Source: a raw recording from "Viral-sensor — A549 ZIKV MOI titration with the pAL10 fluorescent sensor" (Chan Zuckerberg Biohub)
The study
Live A549 human lung adenocarcinoma cells carrying a fluorescent Zika-virus sensor were filmed on a Dragonfly confocal. The collection has an uninfected control well and wells given Zika virus at MOI 0.2, 1 or 5, with 16 fields per condition, as part of a viral-sensor timelapse effort.

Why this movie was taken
It is one field of the MOI 0.2 well (well 06), the lowest dose; nobody chose it for what it shows, and it may be uneventful. Left panel: pAL10 fluorescence (white). Right panel: label-free phase of the same field, one plane. From general knowledge, not the record, such flavivirus sensors are anchored in the endoplasmic reticulum and move into the nucleus once the viral protease cuts them. 100 frames, 30 min apart, 0 to 49.5 h after the first frame; time since infection is not recorded. 0.412 µm per pixel. Fluorescence is a projection that may not span the cells' whole depth, shown at gamma 0.7 with fixed contrast; the brightest parts can saturate. Bleaching, drift and focus are uncorrected. Fields of one well may overlap.

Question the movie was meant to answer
Does the sensor's brightness or location within cells change over time at this dose, in which cells and when, and do cell number or shape change?

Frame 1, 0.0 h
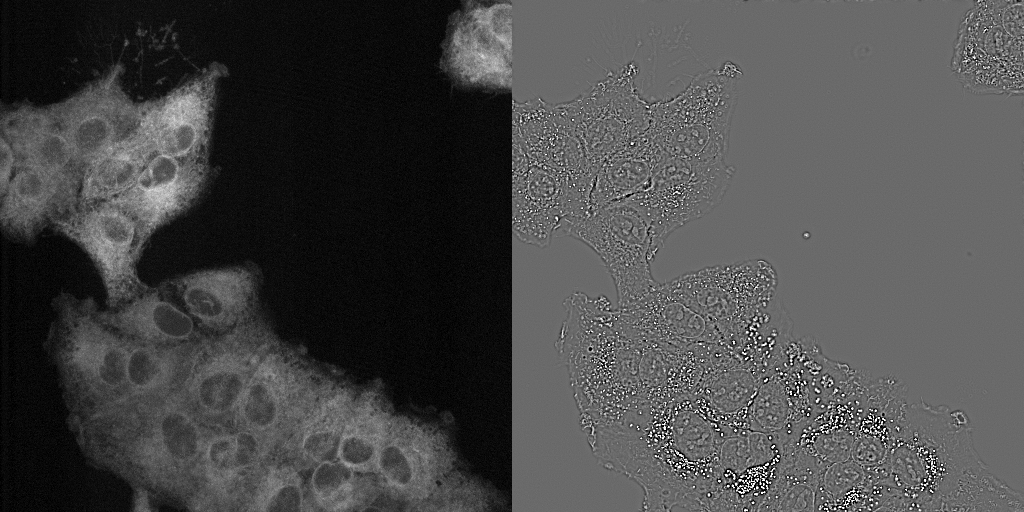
These A549 cells, a lung epithelial line, carry a Zika sensor whose location should report viral protease activity. In flavivirus sensors of this type, the reporter is held on the endoplasmic reticulum (ER), where the virus also translates its polyprotein and builds replication compartments. When NS2B-NS3 protease cuts the tether, the freed fluorescent part moves into the nucleus. At MOI 0.2 most cells should escape the first round of infection, so any switching would probably begin in scattered cells and could spread later as progeny virus is released.

At this moment the sensor looks uncleaved in every cell that can be judged. It fills a mesh-like cytoplasmic network and outlines the nuclear envelope, which is continuous with the ER, while the nuclei stay dark. Bright lines within a few nuclei are probably envelope folds rather than released reporter. Expression differs between neighbours, so a cell's nuclear-to-cytoplasmic balance will say more than its brightness.

The cells are spread and attached in islands with open space to grow into, and thin fibres left beyond the upper island's edge suggest recent retraction or migration. Refractile granules, possibly lipid droplets or vesicles, crowd around nuclei in the lower island. No cell is clearly rounded up or dying, but early infection before detectable cleavage cannot be excluded.

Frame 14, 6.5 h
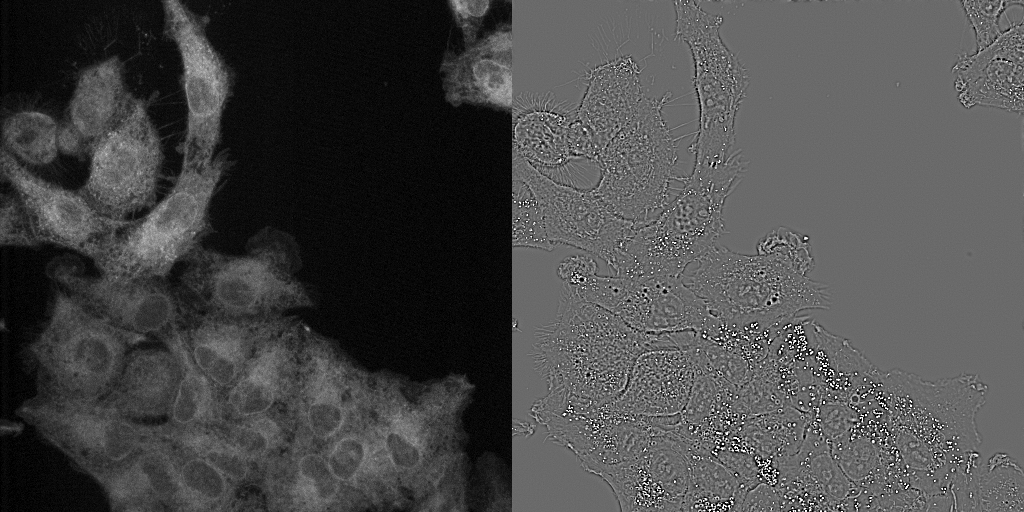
The upper island is loosening into individual migrating cells. Gaps open between neighbours by 1-2 h, and by 4.5-6.5 h two cells are drawn out into spindles with fine retraction fibres along their sides. Cell contacts are probably yielding to actomyosin pulling as edges crawl into open space. A549 cells scatter this way without virus, so this is not evidence of infection.

The lower island is already proliferating. Two cells show dark, ER-free centres at 2.5 h, probably chromosomes, and split by 3.0-3.5 h; a third follows at 3.5-4.0 h. Gaps open as they round and close by 4.5 h, when the daughters have rimmed, darker nuclei again.

The sensor still looks uncleaved in most cells, marking the ER mesh and nuclear rims. Some upper nuclei contrast less with the cytoplasm, notably in the compact central cell, but a thicker cell projects more ER over its nucleus, so this is not convincing nuclear entry.

At the upper island's outer side, one cell is round at 5.5 h on a fan of retraction fibres and has reshaped by 6.0 h; a second is round at 6.5 h. A cell in the lower island has lost its clear dark nucleus. These may be entering or leaving mitosis, when envelope breakdown abolishes nuclear exclusion without protease.

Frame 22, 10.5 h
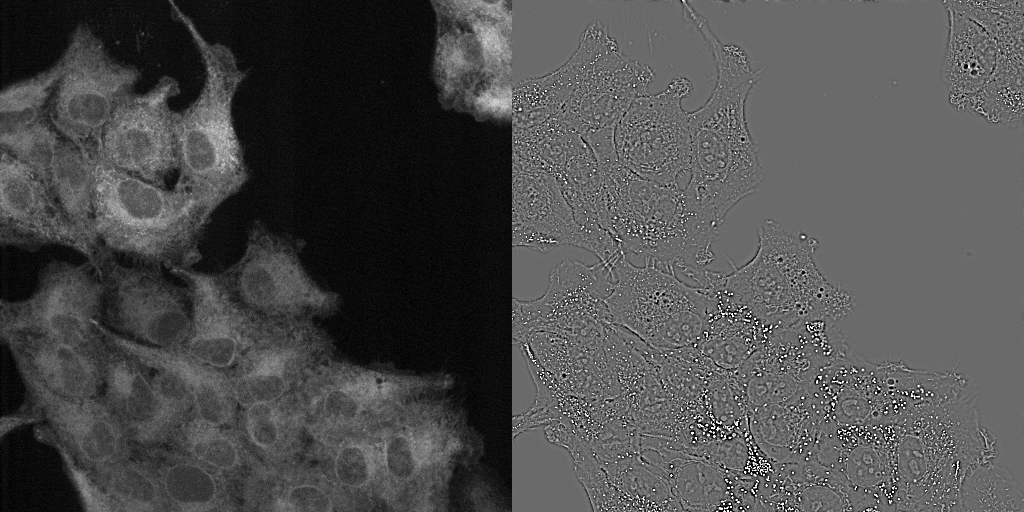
The lower island is proliferating. By 7.0 h two neighbouring cells, one of them the cell whose dark nucleus had faded, have become four rounded cells in two pairs, most simply read as two near-simultaneous divisions. By 8.0 h they have flattened back into the sheet, and their sensor again marks ER around darker nuclei. The earlier loss of nuclear exclusion is therefore explained by mitotic envelope breakdown rather than protease. The rounded upper cell probably divided too, since two spreading cells with separate nuclei lie there by 8.0 h.

The upper island's loosening proves reversible. The spindle-shaped cell breaks its lower link to its neighbour by 8.0 h, then broadens and rejoins the group by 10 h, nearly closing the gap between them.

The compact central cell now shows a clearer, darker nucleus, supporting the thickness explanation. Dense perinuclear sensor in its neighbour could be ER crowding and is not specific to viral remodelling. No nucleus shows convincing reporter accumulation, so there is still no visible sign of cleavage.

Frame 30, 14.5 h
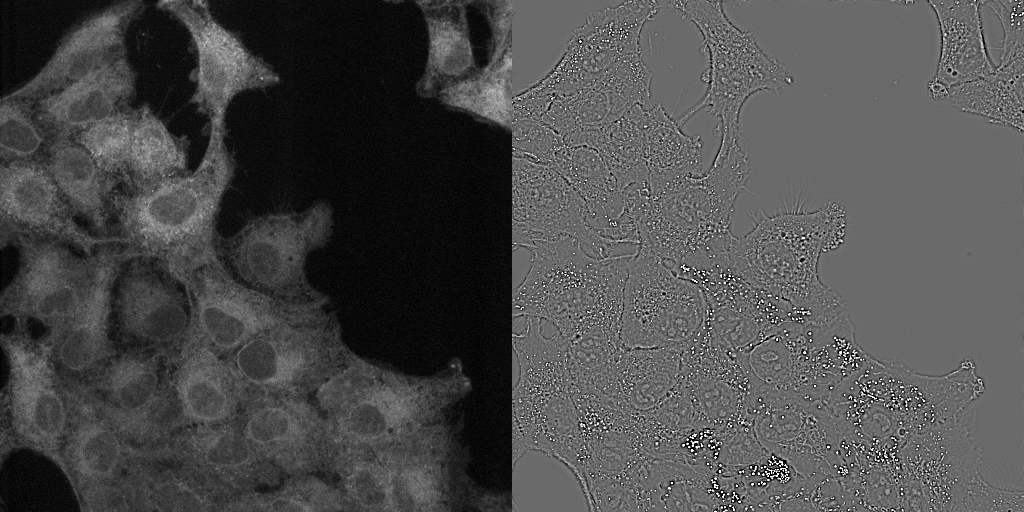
The compact central cell of the upper island divides. It pulls in from its neighbours by 11.0 h and is round by 12.0 h, held by radial retraction fibres, with its ER sensor in a ring around a central zone that is probably occupied by the chromosomes and spindle. Two daughters are separate by 12.5 h and spread back against their neighbours by 14 h. Their nuclei remain indistinct at 14.5 h, longer than in the earlier lower-island divisions. Thick, freshly divided cells with ER above the nucleus could explain this, so it is not yet evidence of cleavage.

As the dividing cell rounds, a gap opens beside it. The spindle-shaped cell narrows again, staying tied to the cell with dense perinuclear sensor by a thin bridge. That second cell keeps a dark nucleus, which argues against detectable cleavage there. Below it, the two islands are knitting together, while the vacuolated edge cell pushes out a ruffling lobe. Other readable nuclei still exclude the sensor.

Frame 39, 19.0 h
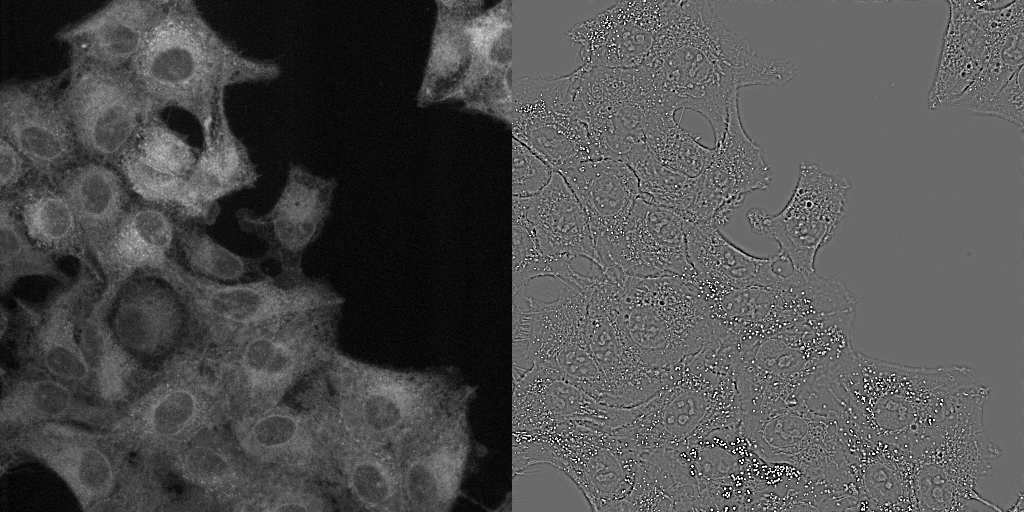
Three more divisions probably reshape this front and the sheet behind it. A cell deeper in the upper group is round at 15.5 h around a small dark centre, and two compact cells lie there by 16.5 h. The neighbour with dense perinuclear sensor loses its dark nucleus by 16.0 h and is round by 17.0 h, held by a fan of retraction fibres. A dark bar inside it probably marks chromosomes that exclude ER. By 17.5 h it has split; one daughter extends a lamella toward the spindle-shaped cell's bridge, while the other shows a darker nucleus with a rim by 19.0 h. The vacuolated edge cell shrinks at 16.0 h, and two cells occupy its place by 17.0 h, most simply its daughters. Both have distinguishable nuclei at 19.0 h, one still crawling outward.

The compact central cell's daughters remain different: 6.5 h after separating, their nuclei are still about as bright as their cytoplasm. Delayed envelope reassembly is now an unlikely explanation, but both stay compact, so overlying ER could still hide nuclear exclusion. They are candidates for early sensor release, not proof. The large round cell below also has a hazier nucleus, while most others still exclude the sensor.

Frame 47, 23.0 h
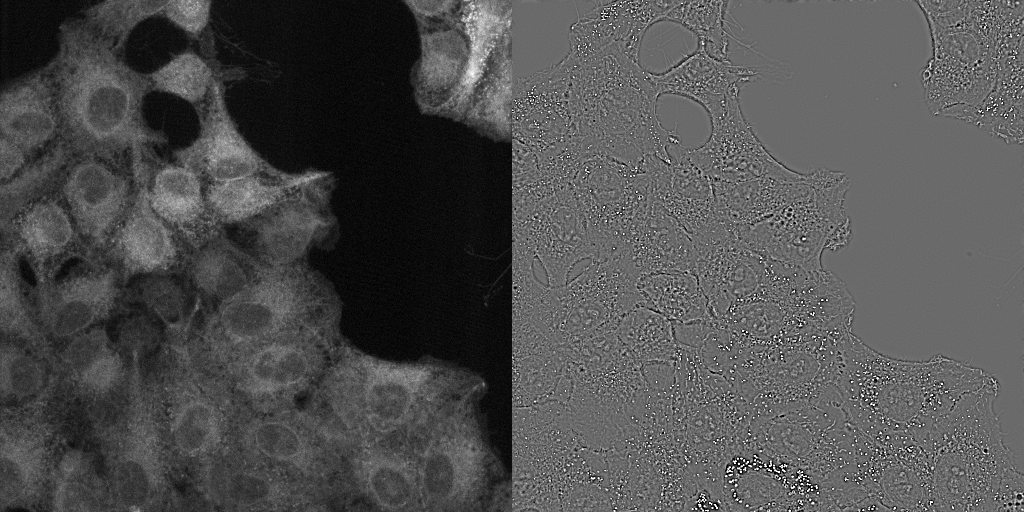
The compact central cell's daughters regain readable nuclear exclusion by 20.5 h, with darker nuclei and ER-rich rims. This weakens the case for early sensor release noted at 19.0 h; compact shape and overlying ER explain their earlier haze better, since reporter already cut free would not be expected to return to the ER.

Two more cells divide. The large hazy cell below rounds by 22.5 h around a dark centre, probably chromosomes excluding ER, and two smaller cells lie there at 23.0 h. The spindle-shaped cell, which had broadened into the large cell at the top, is still spread at 22.0 h, round and ringed by retraction fibres at 22.5 h, and replaced by two compact, probable daughters at 23.0 h. Their uniform sensor is expected so soon after mitosis.

Before that division, the group joined to the spindle-shaped cell had met the daughters of the vacuolated edge cell, making the front continuous. Compact bright cells nearby have nuclei that fade and reappear between frames, so no nucleus shows sustained reporter gain, and proliferation continues.

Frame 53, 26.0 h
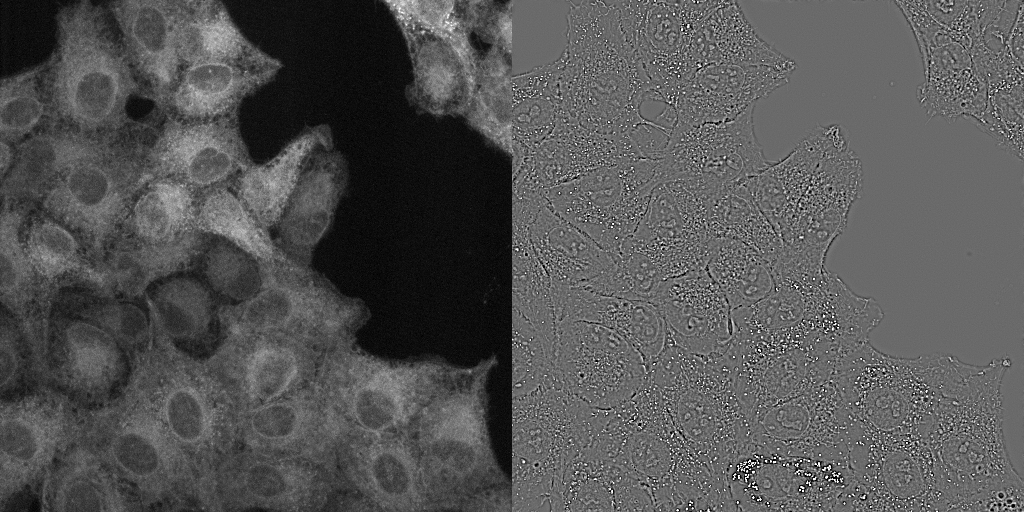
The front is healing its own gaps while the newest daughters return to interphase. The compact daughter between the two upper holes has a rimmed, darker nucleus by 23.5 h, confirming that its uniform sensor was mitotic. It spreads and points a protrusion into open space as its neighbours close in, leaving one small hole by 26.0 h.

Below, the bright compact cells are migrating. One turns its pointed, ruffling end outward, while its neighbour draws into a wedge. Their nuclei lose contrast as they narrow, which thickness and overlying ER could explain. A cell deeper in the sheet has a long tail that thins to a faint thread by 26.0 h, so full rear detachment is not shown.

A large, dim, rounded interior cell has a bright centre from about 24 to 26 h without dividing, which could be mistaken for sensor release. By 25 h, however, a darker nucleus with a fine rim is visible pressed against one side of the bright mass. The mass is therefore more likely ER heaped beside the nucleus. Most other readable nuclei still exclude the sensor, and no cell is visibly dying.

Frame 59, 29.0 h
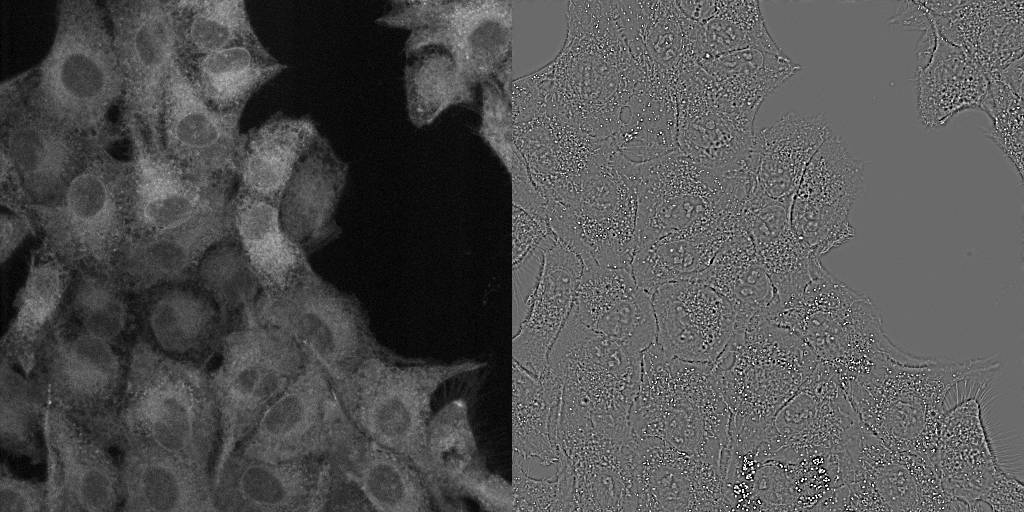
The dim interior cell with the bright centre still looks uncleaved. By 27.0 h its nucleus is a darker, rimmed oval pushed to one side, and the bright mass lies mainly beside it, so the signal is probably heaped juxtanuclear ER. An adjacent dim cell has the same arrangement. Flaviviruses can concentrate ER beside the nucleus (PMC10754076), but cells in an uninfected control field of this experiment also heap ER there, so the shape alone does not show infection.

Deeper in the sheet, cell contacts are giving way. A gap opens by 26.5-27 h, crossed by fine fibres. The bright tailed cell has a clear downward process again at 26.5-27.5 h, so its tail was not simply lost; its body then narrows into a spindle, consistent with contraction and migration. The bright compact pair at the front broadens, and both regain rimmed nuclei by 29.0 h.

Between 28.5 and 29.0 h, a cell at the lower outer edge abruptly pulls in, leaving a fan of retraction fibres. Its clear nucleus is replaced by an irregular dark bar, probably chromosomes excluding ER, so this is most likely mitotic rounding.

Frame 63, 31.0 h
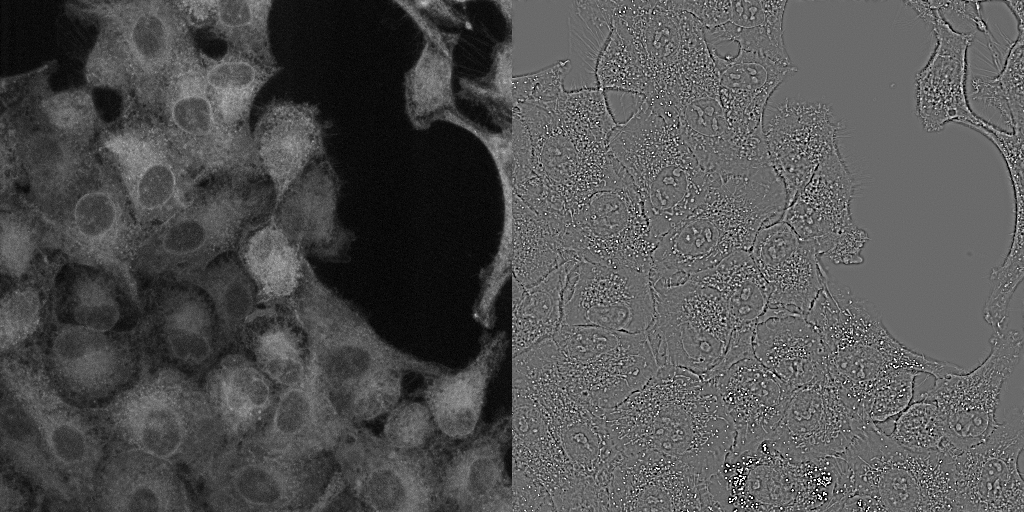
A burst of cell division is filling the sheet, and it explains the lower-edge cell's sudden retraction at 29.0 h. By 29.5 h two smaller, rounded cells lie in its place, one above the other. The upper one has a visible nucleus as it spreads at 30.0 h, and both are spread with separate nuclei by 30.5 h, most simply its daughters.

An interior neighbour rounds at 29.5 h around a dark bar, probably chromosomes excluding ER, and splits by 30.0 h. The adjacent edge cell repeats this at 30.5 h, leaving two compact cells by 31.0 h. A cell at the upper outer side also rounds at 30.5 h and probably divides. The bright strands and spots in these cells probably reflect mitotic ER remodelling, since they vanish as daughters form; the interior pair already shows rimmed nuclei.

The opposite island sends a long process down the gap, nearly meeting a protrusion from the compact edge cell by 31.0 h. The dim interior cells keep darker, off-centre nuclei beside heaped ER, so cleavage is still not evident.

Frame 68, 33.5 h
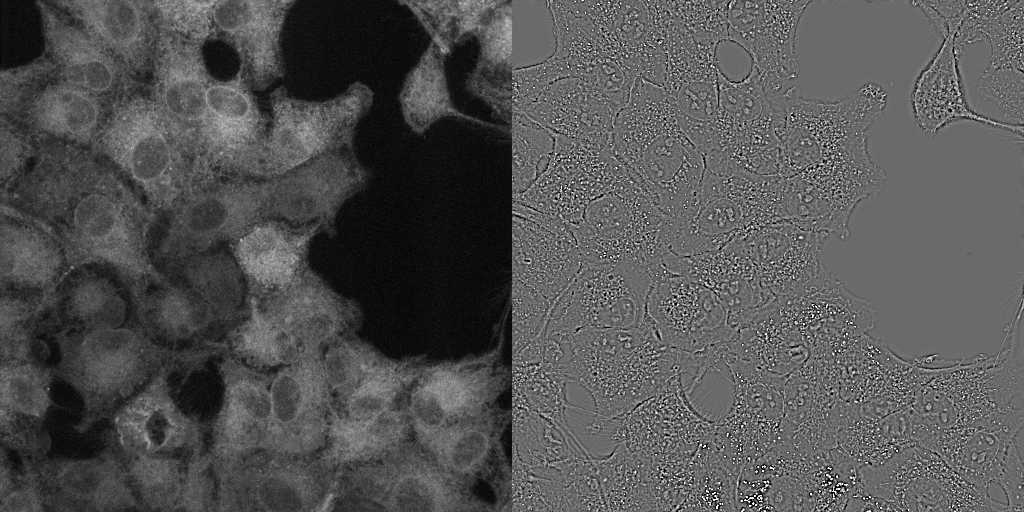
The lower sheet is still remodelling around division. The interior cell with a clear, rimmed nucleus keeps it until about 33.0 h. By 33.5 h it has rounded up, with dense ER around a dark bar, probably a metaphase plate excluding ER. A gap opens beside it by 33.0 h and widens as the cell rounds, suggesting that mitotic retraction and neighbour tension strain the contacts together. Earlier divisions are resolving: two small neighbouring cells with separate nuclei at the upper outer side support the division suspected at 31.0 h, and the compact lower-edge cells flatten and show nuclei again.

The bridge from the opposite island is short-lived. It joins the lower front by 31.5 h, then thins and withdraws, leaving fine fibres by 33.0-33.5 h. The front cell beside it pulls back at 32.5 h, leaving its own retraction fibres, then pushes out a new lamella. The upper front cells keep ruffling outward.

The dim front cell's hazy nucleus is darker at 33.5 h, so cleavage is still not evident.

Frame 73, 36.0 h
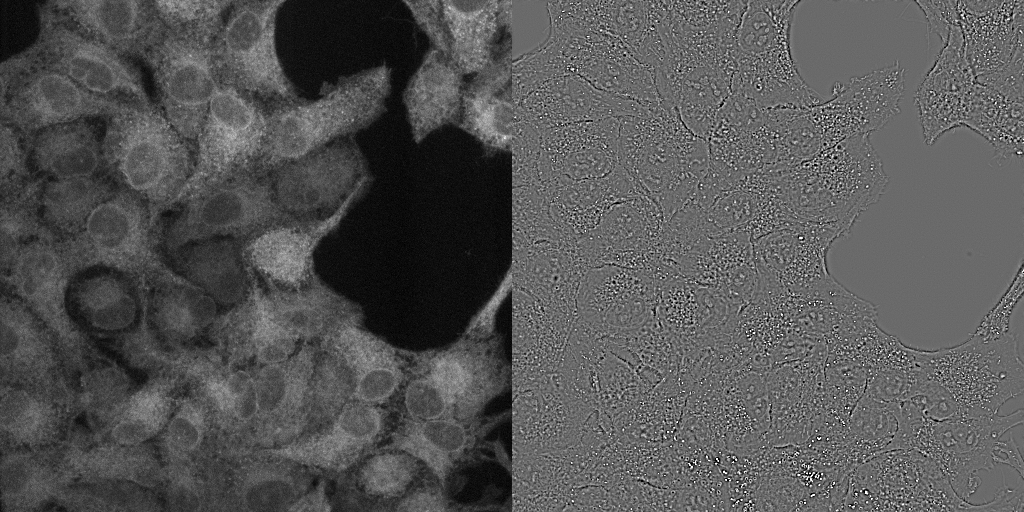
Division keeps adding cells to the sheet, and neighbours close most of the gaps it opens. The interior cell with the dark bar has split by 34.0 h, confirming that it was in mitosis; the hole beside it briefly widens, then closes as the daughters spread, and both have readable nuclei by 36.0 h. A dim cell farther from the front pulls in at 34.0 h, and two dim cells with darker nuclei lie there later, probably its daughters. Another dim interior cell rounds at 35.5 h and may be following.

Neighbours spread over the small upper hole and seal it by 35.0 h. At the same time a nearby junction gives way: a thin spot there becomes a narrow slit by 35.0 h and stays open at 36.0 h, so tension in the sheet is probably being shifted rather than removed. At the front, the upper cell lengthens until it almost touches the opposite island, which sends a new ruffle-tipped process at 34.5 h that rejoins the lower front by 35.0 h.

The dim interior cell with heaped ER still has a darker, off-centre nucleus. The compact cell at the lower edge has a bright centre at 36.0 h, but it was rounded at 35.0 h, so thickness or recent mitosis is likelier than cleavage.

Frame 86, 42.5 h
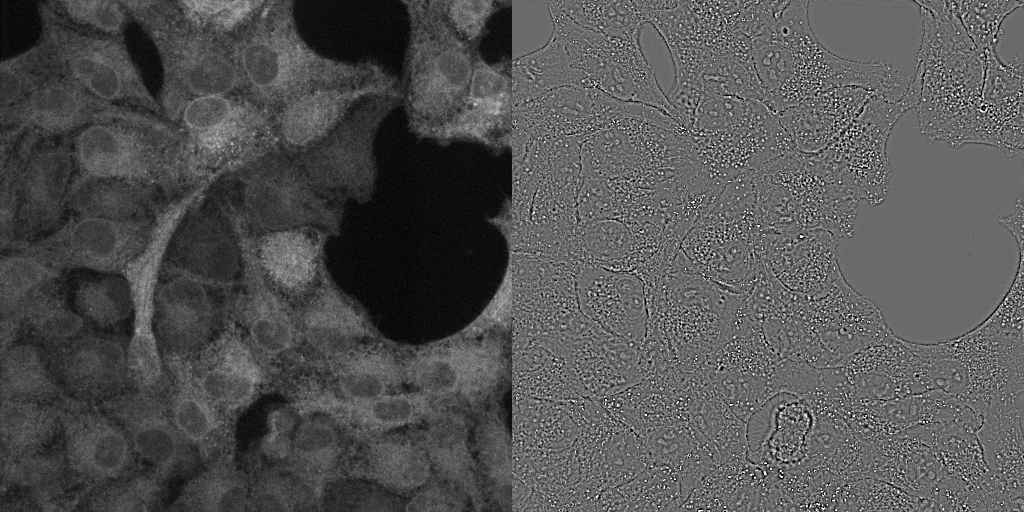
The front is bridging the open space by collective spreading. The upper front cell nears the opposite island by 38-39 h and joins it by 40.5 h. The dim front cell then spreads a broad lamella along this bridge, probably through actin-driven protrusion with the attached neighbour as support. The compact bright cell beside it loses its long process by 41.5 h and rounds up further, consistent with contraction after losing that attachment.

Deeper in the sheet, a bright cell stretches from a wedge at 39.0 h into a long spindle by 42.5 h, probably squeezing between or over its dim neighbours. Near the bottom, a large cell has a dark, ER-free bar at 38.5 h, probably chromosomes, and two small daughters lie in a gap in its place at 39.0 h; they refill the gap by 40 h. A smaller neighbour repeats this, with bright ER strands around a dark-flecked centre at 42.0 h and a figure-eight shape at 42.5 h that suggests cytokinesis.

The compact bright cell's nucleus stays unreadable throughout, but its thickness could hide exclusion. Many other nuclei remain darker than their cytoplasm, so cleavage is still not evident. The sensor dims by about a tenth over this interval. Uninfected control fields lose a similar share over the same hours, so bleaching or another shared cause is likelier than infection.

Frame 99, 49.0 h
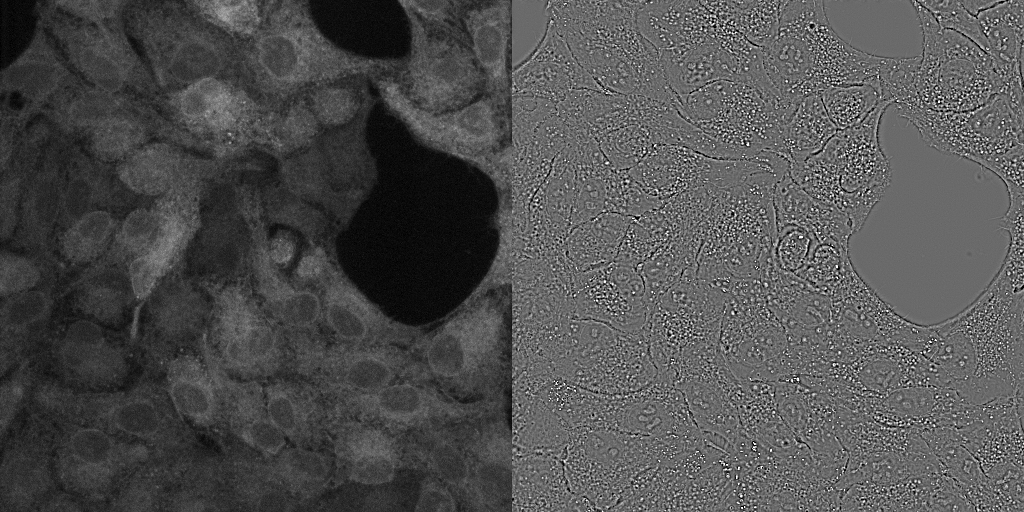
The crowded front is still dividing, and this reshapes its bridge to the opposite island. A dim front cell rounds at 45.5 h, and two small rounded daughters occupy its place by 46.0 h. The upper front cell pulls back to a thin tether by 47.0 h, rounds, and splits by 48.0 h; its dim neighbour helps keep the islands joined.

Division continues behind the front as well. One interior cell shows a dark bar, probably chromosomes excluding ER, at 45.0 h and two small daughters at 45.5 h. Another shows a bar at 47.0 h and is rounded and pinched, opening a gap, at 47.5 h.

The compact bright cell stays unreadable until 48.0 h, then is replaced by two small, round, probable daughters at 49.0 h. That fits cytokinesis better than death, though later spreading would settle it. Its earlier compactness lasted too long to be ordinary mitosis alone.

Near the bottom, two round daughters replace the figure-eight cell by 43.0 h and its gap is filled by 43.5 h without visible debris, so it divided. The long spindle loses its upper reach by 43.5-44.5 h, then shortens and broadens, leaving a thin tail, consistent with contraction after detachment. Spreading neighbours close the slit-like upper gap by 49.0 h.

Many interphase nuclei still exclude the sensor, so cleavage is not evident, but undetected infection remains possible.

